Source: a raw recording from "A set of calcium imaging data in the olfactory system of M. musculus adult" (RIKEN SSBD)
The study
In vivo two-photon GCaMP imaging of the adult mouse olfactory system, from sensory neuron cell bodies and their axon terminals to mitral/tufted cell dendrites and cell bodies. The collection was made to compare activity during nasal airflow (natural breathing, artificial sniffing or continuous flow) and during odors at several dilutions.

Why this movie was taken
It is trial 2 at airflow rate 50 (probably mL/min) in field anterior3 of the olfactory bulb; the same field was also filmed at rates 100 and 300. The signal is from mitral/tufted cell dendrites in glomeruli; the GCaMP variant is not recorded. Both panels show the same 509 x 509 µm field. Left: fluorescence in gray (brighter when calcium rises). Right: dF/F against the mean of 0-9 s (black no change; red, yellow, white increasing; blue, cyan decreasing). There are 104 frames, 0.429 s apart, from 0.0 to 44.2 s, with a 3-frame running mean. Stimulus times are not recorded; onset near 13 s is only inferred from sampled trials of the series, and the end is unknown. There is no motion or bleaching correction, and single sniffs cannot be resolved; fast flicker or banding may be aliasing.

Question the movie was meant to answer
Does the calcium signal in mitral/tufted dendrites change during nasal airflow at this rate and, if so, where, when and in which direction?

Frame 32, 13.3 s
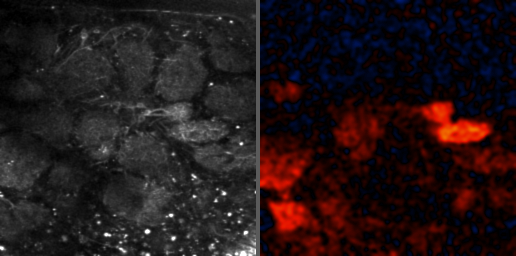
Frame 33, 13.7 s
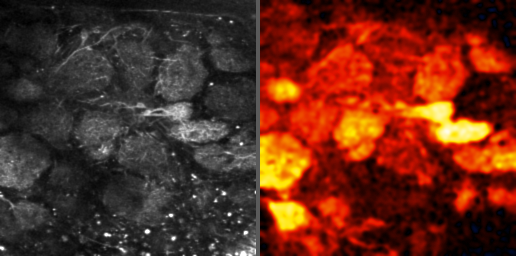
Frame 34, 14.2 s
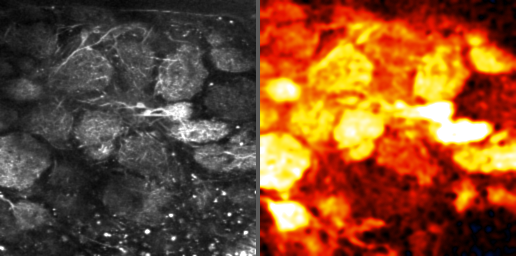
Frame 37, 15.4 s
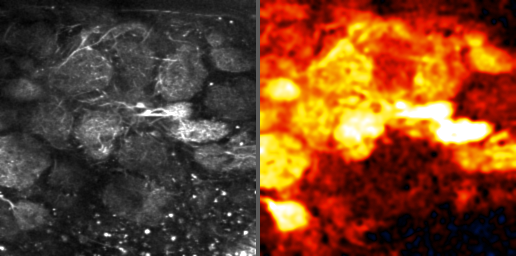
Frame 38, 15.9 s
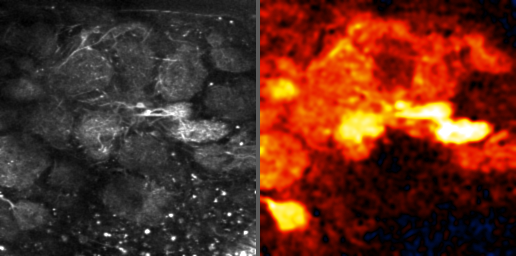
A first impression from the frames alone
The weak late rise is roughly the complement of the onset response. Frames: at 26-31 s the rise is clearest in tufts whose 13-15 s response was weak or short, including the glomerulus below the central one (about three quarters of its gain lost by 15.4 s), the large lower one (about 20% gain) and the middle upper one. The right-hand pair and upper right glomerulus, strongly driven at onset, stay near or slightly below their means. The notes say the late rise recurs in repeat trials for two of these glomeruli. Established: mitral/tufted cells can show offset and rebound responses, and interglomerular inhibition exists. Inference: airflow may recruit two classes of glomeruli, one excited at onset and one inhibited or bypassed during flow and released later. The notes treat the late rises one by one and do not test them against the onset map. The match is imperfect: an upper-left patch with a solid onset response also rises weakly near 27.5 s.

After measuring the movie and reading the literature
Weak airflow leaves a faint, glomerulus-specific after-response
About ten seconds after a gentle nasal airflow began (probably just after it stopped), a faint, repeatable calcium rise appeared in certain olfactory bulb glomeruli, mostly among those that responded less at the start, and it was weaker after stronger flows.

What cannot be tested comes first: there is no flow log, no breathing trace and one field, and I drew the glomeruli after seeing the onset map. The cause is therefore open.

When air flows through the mouse nose at the lowest rate, nearly every glomerulus lights up at 13-15 s and is dark again by about 18 s. Near 25 s a much weaker glow appears, unequally. The first reader proposed a rough negative image of the first response. The glow is real; the negative image is a tendency.

The late rise averages 12% in the small inward glomerulus and the one below the central glomerulus, 8-10% in the middle upper and an upper-left patch, and near zero in pair A and lower-left. In 15 of 19 glomeruli it exceeds both the preceding and the final level in all four rate-50 trials. Its map repeats (r 0.75-0.92); baseline maps do not. Drift persists to the end whereas the glow vanishes, and bright control cells stay flat. A 1.3 s running mean could not produce it.

At rate 300 the plateau collapses at 23.2-24.5 s, and at rate 50 the rise is half complete at 24.5-24.9 s in five of six glomeruli timed. It is thus probably a response to flow-off (inference). It is smaller than in every rate-50 trial in 16 of 19 glomeruli at 100 and 15 of 19 at 300, with one trial each.

Gain exceeds 5% in 6 of 9 weaker-onset and 1 of 10 stronger-onset glomeruli; rho is -0.57, p 0.013. The sign holds in 4 of 4 rate-50 trials and when peak and late come from different trials (-0.64, p 0.003; -0.42, p 0.077). Against it: p rises to 0.052 without the two best glomeruli or in absolute fluorescence; the large lower glomerulus, weakest at onset, gains only 4-5%; small tiles agree only inside glomeruli (-0.50) and reverse outside (+0.33); at 300 there is no relation. Strong responders also end lower at 34-44 s (rho -0.52), and correcting for this leaves p 0.077, so lasting adaptation may explain part.

Release from inhibition is one option, not shown. Four of seven clear risers dip first, but three do not, and only two of eight strong dippers rise above 5%. Returning input or a breathing change at flow-off is at least as likely; sniff bursts can mimic offset responses (PMC3610170).

Offset responses and suppression scaling with excitation are known. An after-map of pure airflow, tending inverse to onset, was not found in what I could search, but the probable source paper was not readable.

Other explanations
Probabilities are for the main cause of the pattern.
1) Return of spontaneous or breathing-driven input, or a sniff burst, after flow-off, about 40%. For: timing; 15 of 19 ROIs rise together; offset sniff bursts give apparent offset responses in awake mice (PMC3610170). Against: fixed unequal map; breathing and anesthesia not recorded, so untested.
2) Adaptation or undershoot in strongly driven glomeruli over a broad weak rise, about 30%. For: rho -0.52 between peak and 34-44 s level; late minus post falls to p 0.077; late minus post also shrinks with rate (5.0-6.6% at 50, 2.0% at 100, 0.8% at 300). Against: late minus post keeps the sign; small inward still rises about 10% at 300.
3) Two classes, one inhibited during flow and rebounding (first reader), about 20%. For: 4 of 7 ROIs with late gain >5% dip more than 2% first (below-central, TL, Lmid, right lower). Against: 3 of 7 (small inward, middle upper, Rmid) do not dip; 8 ROIs dip more than 4% and only 2 of them gain >5%; dip does not predict gain (rho 0.25-0.32, wrong sign); 300 gives less late rise. Hidden inhibition cannot be excluded, as calcium cannot show suppression well near a low baseline.
4) Drift, focus, bleaching, blood volume, under 10%. Drift persists while the rise reverses; control cells flat; blood flow not measured.
5) Chance fluctuation, under 3%: baseline windows do not repeat.

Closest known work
Nearest opened: PMC3610170 (passages): mitral/tufted GCaMP2, apparent responses at odor offset with sniff bursts. Same: output-neuron calcium, offset timing. Differs: odor, sniff-locked, no inverse onset map in the passages read. PMC11908152 (opened, passages): suppression in some mitral/tufted glomeruli scales with excitation in others; odor, no rebound map in passages read. PMC8127944 (opened, passages): extends its window because inhibition can cause rebound in tufted cells (citing Cavarretta 2018, not read); odor plume. PMC3027679 (opened, passages): airflow alone modulates rat mitral/tufted firing. PMC13116878 (opened, passages): airflow affects basal glomerular activity. PMC4219419 (opened, no match for offset or rebound). PMC3578271 (abstract only): juxtaglomerular cells code odor offset. Left as new: a repeatable map after pure airflow, tending inverse to onset and weaker after the stronger flows filmed, in one field.

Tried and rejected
Decay speed (rho -0.12), brightness, x-position, baseline variability, suppression during flow (wrong sign) as predictors. Detector offset 0-8 (rho -0.53 to -0.59), dark-area subtraction, drift and duplicate frames did not remove it. The late-minus-flow correlation at 300 (-0.97) is trivial: the plateau is still high before flow-off. The all-tile null looked like a refutation; split by ROI it is -0.50 inside and +0.33 outside, the latter perhaps shared out-of-focus light (inference). The 'vessel' area carries out-of-focus onset light (+95 to +159%), so subtraction overcorrects the onset but hardly the late window. PROCESSING: the 3-frame running mean (1.3 s) cannot make a rise lasting about 7 s nor a repeatable map. dF/F division: shared baseline would favor a positive, not negative, correlation; absolute dF weakens it to p 0.052. Averaging four trials did not create the sign (4 of 4). Display is 8-bit with gamma, inverted here as 1/0.8; few saturated pixels (0.1%). Single optical plane: out-of-focus light remains. Not run: remaining 100 and 300 trials (movie limit), breathing and flow log (not supplied).

